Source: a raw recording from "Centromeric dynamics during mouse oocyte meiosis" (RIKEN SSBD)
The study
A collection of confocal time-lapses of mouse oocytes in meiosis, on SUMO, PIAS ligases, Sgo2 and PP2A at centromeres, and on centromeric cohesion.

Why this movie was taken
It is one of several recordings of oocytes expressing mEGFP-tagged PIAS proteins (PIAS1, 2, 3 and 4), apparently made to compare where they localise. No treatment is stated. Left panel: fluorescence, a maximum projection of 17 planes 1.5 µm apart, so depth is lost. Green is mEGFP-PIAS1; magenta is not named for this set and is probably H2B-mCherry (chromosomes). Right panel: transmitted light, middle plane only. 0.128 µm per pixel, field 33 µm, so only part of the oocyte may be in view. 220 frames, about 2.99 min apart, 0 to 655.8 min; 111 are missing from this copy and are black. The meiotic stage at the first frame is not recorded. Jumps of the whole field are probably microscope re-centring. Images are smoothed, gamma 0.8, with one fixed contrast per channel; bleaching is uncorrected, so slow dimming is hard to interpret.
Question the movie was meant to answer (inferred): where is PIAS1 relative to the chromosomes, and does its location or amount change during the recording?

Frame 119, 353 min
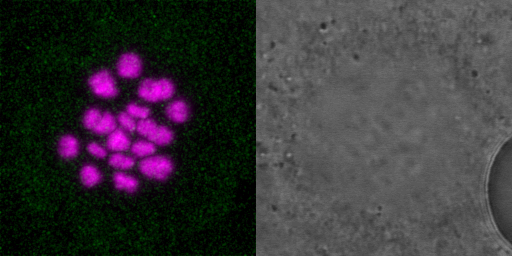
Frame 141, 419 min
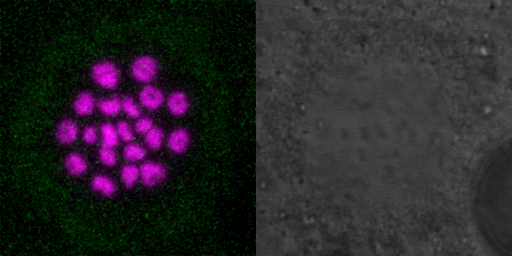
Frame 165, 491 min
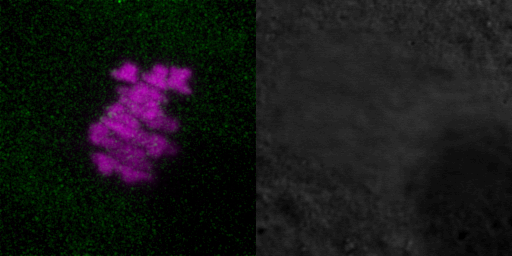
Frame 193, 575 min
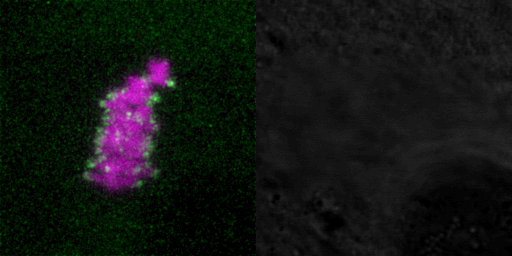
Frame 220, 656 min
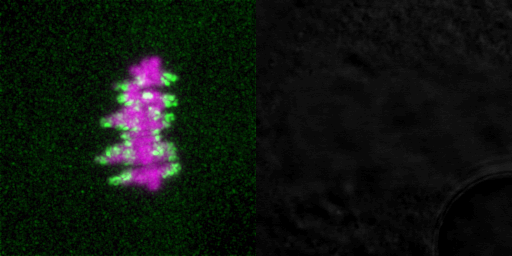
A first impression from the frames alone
PIAS1 loads onto centromere-proximal sites late, mostly after the plate has tightened, and is still rising at the end. Frames: bivalents carry no detectable PIAS1 through most of prometaphase. Weak grains appear from about 473 min, foci line both flanks by 530-536 min, and they reach the display limit by 656 min. The plate has narrowed by about 518 min and then holds its width, so most loading follows alignment. Established: homologous centromeres face opposite poles in metaphase I, so the paired flanks fit centromeres or kinetochores. Inference: time in metaphase, stable tension, or a SUMO- or phosphorylation-dependent site could open binding, perhaps to prepare cohesin protection or release. The cytoplasm also brightens slowly, so accumulating tagged protein is a rival explanation, although the foci rise far more.

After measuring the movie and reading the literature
PIAS1 gathers at chromosome ends before anaphase
In three of three well-imaged mouse egg cells a tagged SUMO-attaching enzyme (PIAS1) gathered late on the chromosomes: in two it was detectable before the chromosomes separated, and in one it built up on the pole-facing sides although they never separated during the movie.

What cannot be tested here comes first: no centromere marker, no endogenous PIAS1, no mEGFP-only control and no perturbation, so the site's identity and the cause stay inferred.

A mouse oocyte (L9) expressing mEGFP-PIAS1 starts with the ligase filling the nucleus. After envelope breakdown it leaves the chromosomes almost entirely; grains linger at 90 min and are gone by about 114 min. Late in prometaphase and in the end-on plate the bivalents carry no more green than the cytoplasm (7.1 against 8.7 at 428 min). From about 485 min grains return, and by 557 min about 45 foci sit on the chromosomes, biased to both pole-facing flanks and often doublets. The flank bias is moderate (53-74% against 40% for a uniform spread), and foci over the middle are as bright, as projection would give. Brightness rises about sixfold by 656 min, clipping at the end, while cytoplasm about doubles. The first reader's observation holds.

The account needs two changes. The plate did not simply tighten before loading: from about 335 to 450 min about twenty round bivalents are seen end-on, and the narrowing at 456-518 min is mostly the spindle turning side-on. Loading therefore probably starts an hour or more after alignment, though L9's exact onset is blurred by the turn and a dark zone near the oil drop. Rotation does not create the foci: L8, side-on from about 238 min, also loads late, and end-on foci are visible in L5.

Second, L9 does not divide during the movie. A late rise appears in 3 of 3 testable PIAS1 oocytes. In 2 of 2 that divide, foci are detectable before anaphase and climb further through telophase into meiosis II. In the one that does not, PIAS1 still loads, later and to a lower ratio. Anaphase is thus not strictly needed, on one oocyte, but may boost loading. The spread in onset argues against a strict clock. L8 is already weakly positive at 349-385 min, and ratios in L5 and L8 fall again late. PIAS1 L11 is too noisy to count.

Expression from injected mRNA remains the main rival; it does not explain a ratio from about 0 to 14 unless binding is cooperative.

The nearest paper opened, PMC8094117, cites Ding et al. 2018, evidently the source, for PIAS at oocyte centromeres. I could not read Ding. Centromeric PIAS is therefore known; loading before, and in one cell without, anaphase is what may be left as new. Others place SUMO2/3 on oocyte chromosomes or centromeres in meiosis I.

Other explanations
1. Expression only: translation from (presumed) injected mRNA slowly fills sites. For: cytoplasm about doubles in L9 and rises in L5 and L8. Against: L9 ratio goes from about 0 to 14. A nonlinear, cooperative binding could still do it; no test available. 0.25-0.3.
2. Rotation or focus revealing pre-existing foci. For: in L9 onset coincides with the turn to side view and with a dark zone by the oil drop. Against: end-on foci are visible in L5 frames 207-217, and L8, with elongated side-on bivalents from about 238 min, shows a late rise. It can shift the apparent L9 onset. 0.04 as full cause.
3. Display scaling or bleed-through: fixed contrast; chromatin green below cytoplasm at 428 min. 0.02.
4. Trigger is alignment or tension. For: foci follow alignment. Against: about an hour or more of end-on plate without foci in L9; L8 stretched bivalents long before clear foci. No nocodazole test. Tension alone 0.15.
5. Delayed or damaged oocyte: L9 does not divide, so it may be abnormal; high PIAS1 could itself delay it. Does not explain loading in L5 and L8, but weakens the non-dividing case as normal biology.

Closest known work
Nearest opened: PMC8094117 (passages): cites PIAS ligases at centromeres in vertebrate mitosis and oocytes (Ding 2018); its own work is yeast Siz1/Siz2 acting on Sgo1. Same: PIAS-type ligase and pericentromere. Differs: no PIAS1 time course in oocytes in the passages read. Left as possibly new: PIAS1 foci before anaphase in 2 of 2 dividing oocytes and build-up without anaphase in 1.
Ding et al. 2018 (no PMC copy, not opened; same dataset): probably reports the centromeric PIAS1; may already contain the metaphase onset.
PMC8206635 (opened): SUMO2/3 at the centromeric region in mouse MI and MII oocytes; modifier, not PIAS1.
PMC11496499 (opened): SUMO-2/3 on mouse oocyte chromosomes already from GVBD and pre-MI; earlier than PIAS1 foci here, which argues against PIAS1 foci being needed for first SUMO-2/3 there.
PMC10172491 (opened): SUMO at centromeres; no oocyte PIAS timing in the passages read.
PMC5222697 (abstract) and PMC4268692 (abstract): C. elegans PIAS/GEI-17 and SUMO; different place, and SUMO falls in anaphase.

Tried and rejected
Missed anaphase I in L9: rejected. After division L5 has one set of about 50 µm² and later central MII foci; L9 keeps an about 17 µm plate of about 100 µm² with foci on both flanks and no second mass or polar body in view; the longest black gaps there (about 21 min) are too short for an unseen division and return. The field is only 33 µm, so this rests on the plate itself.
Projection, smoothing, excerpting: maximum projection hides depth and could stack foci on the plate or misplace them, but cannot create a time rise from a fixed 17-plane stack; half the frames are missing, so onset times have gaps of up to about 30 min. A chromosome set drifting out of the stack could hide foci early (red dips 45%).
Bleed-through: rejected. 'Tightening' before loading: mostly rotation.
Went against the reading: PIAS1 L11 shows no foci enrichment, but its detector counts 64 on chromatin and 61 in cytoplasm at 658 min, so it is uninformative. L8 already has contrast 2.2-3.5 at 349-385 min, so 'absent until late' is strict only for L9. L8 ratio later falls from 45 to 12 and L5 from 35 to 29, partly through clipping and a changing ring, so 'still rising' does not hold there. PIAS4 L7 has no discrete foci until about 4 at the end; PIAS2 L3 foci go 3 to 16 between 336 and 558 min, with the cell abnormal later. Display units are not comparable between movies, and within-movie ratios depend on the black level.
Not run: shuffled-position control, centromere marker, perturbation, mEGFP-only control.

